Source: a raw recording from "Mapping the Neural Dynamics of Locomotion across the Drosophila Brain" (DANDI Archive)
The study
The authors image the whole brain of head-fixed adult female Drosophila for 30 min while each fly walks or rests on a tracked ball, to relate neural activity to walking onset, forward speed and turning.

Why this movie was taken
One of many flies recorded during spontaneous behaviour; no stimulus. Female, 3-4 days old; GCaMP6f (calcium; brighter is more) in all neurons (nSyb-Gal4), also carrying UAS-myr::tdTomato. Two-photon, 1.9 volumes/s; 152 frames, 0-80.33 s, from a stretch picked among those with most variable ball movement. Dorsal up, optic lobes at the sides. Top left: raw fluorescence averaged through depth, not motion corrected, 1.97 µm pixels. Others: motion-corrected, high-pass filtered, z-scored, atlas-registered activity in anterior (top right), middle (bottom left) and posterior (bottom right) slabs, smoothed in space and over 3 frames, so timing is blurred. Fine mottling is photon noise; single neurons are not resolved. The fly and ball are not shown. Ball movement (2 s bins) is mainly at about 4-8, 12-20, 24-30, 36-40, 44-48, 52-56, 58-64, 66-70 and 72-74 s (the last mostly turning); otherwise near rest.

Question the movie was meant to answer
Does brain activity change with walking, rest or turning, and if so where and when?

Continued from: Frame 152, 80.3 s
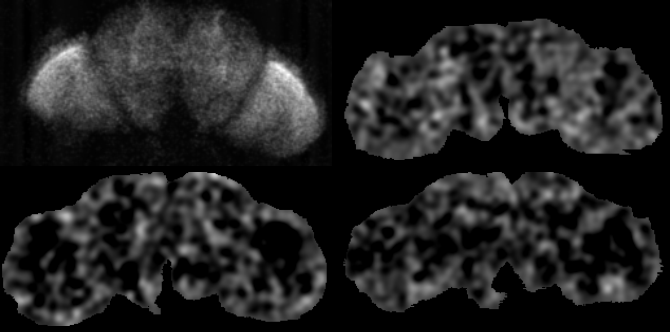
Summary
The fly brain alternates between an active state during walking and a quiet state at rest. Central neuropils combine commands, leg feedback and arousal, while optic lobes add visual signals; GCaMP6f sums these across many unresolved neurites. The clip opens at rest with activity already declining to a trough by about 3.5 s, apart from local ventral foci. Each of nine movement periods then brought widespread but uneven calcium rises, for example at 6.4, 13.3, 26.1, 45.2, 53.2, 60.1 and 68.1 s. Dorsal midline and posterior central neuropil, neuropil beside the oesophagus and lateral optic-lobe patches were often strongest. As movement ended, the central brain usually fell within a few seconds, leaving troughs around 20.2, 41.5 and 58.5 s, probably through lost motor-related drive and feedback plus indicator decay. The optic lobes usually fell later, by about 0.5-2 s. Peaks could change sides (13.3-14.4, 53.7-54.8 s), but one hemisphere's posterior neuropil was on average the stronger in every bout. Both optic lobes became very low in the final rest (78-80 s).

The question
Partly. Brain activity changes with walking and rest: averaged over the bouts, about nine-tenths of the imaged brain is more active during movement than at rest, in all three slabs (clear at 6.4, 26.1, 46.8, 60.1 and 68.1 s), and it empties afterward (20.2, 41.5, 58.5 s). Repetition makes the association convincing for this fly, and raw, unfiltered fluorescence rises and falls in step, so filtering does not create it. Other work also finds a global rise with walking, even in a visually impaired fly [PMC6395010], and similar activity when walking is forced but hardly any when the brain is cut off from the nerve cord [PMC10168698], which favours leg-related feedback. Turning is unresolved: the mostly turning bout raises posterior neuropil on both sides, more on one, peaking at 73.9 s, and the central peak at 38.3-39.4 s comes while the fly turns without advancing, but turn direction is not recorded and walking bouts are lateralised the same way. Two-second movement bins, three-frame smoothing and indicator kinetics prevent deciding whether activity or movement came first. The brain shifts by about 3-4 µm at two onsets (24.5-25.5 and 35.1-36.2 s) and in the last frame, so local patterns there are unsafe.

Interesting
First, ventral foci beside the oesophagus or near an antennal lobe were active during rest and before some bouts (42.0-44.7, 66.0-67.6 s; at 34.6 s a brain shift followed within the smoothing), but not before others. They might reflect preparation, feeding, odour or grooming, which in other flies activates only local regions [PMC6395010]. I am moderately confident of the activity, less of its meaning. Cell-type imaging with leg and proboscis video, then silencing, could test this.

Second, optic lobes outlasted the dorsal centre after most bouts (17.0-19.2, 28.7-30.9, 47.3-47.9 s), though hardly after the seventh, and two other flies in the dataset show a similar lag of about 0.5-1 s. Late in the second and third bouts ventral neuropil beside the oesophagus stayed up with them. An octopaminergic component linking these regions follows walking [PMC10168698], so slow modulation is one explanation and self-generated visual input another. Confidence in the lag is fairly high, in its cause low; repeat in darkness with octopamine neurons silenced.

Third, one hemisphere's posterior neuropil was stronger in walking bouts and the turning bout alike (14.4-14.9, 27.1, 61.2-64.4, 68.6-69.2, 73.9 s). A standing difference between sides, in signal quality or in the fly, explains this more simply than turning in particular bouts. Confidence in the asymmetry is moderate, in its meaning low. Comparing with signed turning speed, using the myr::tdTomato signal as a motion control, would test it.

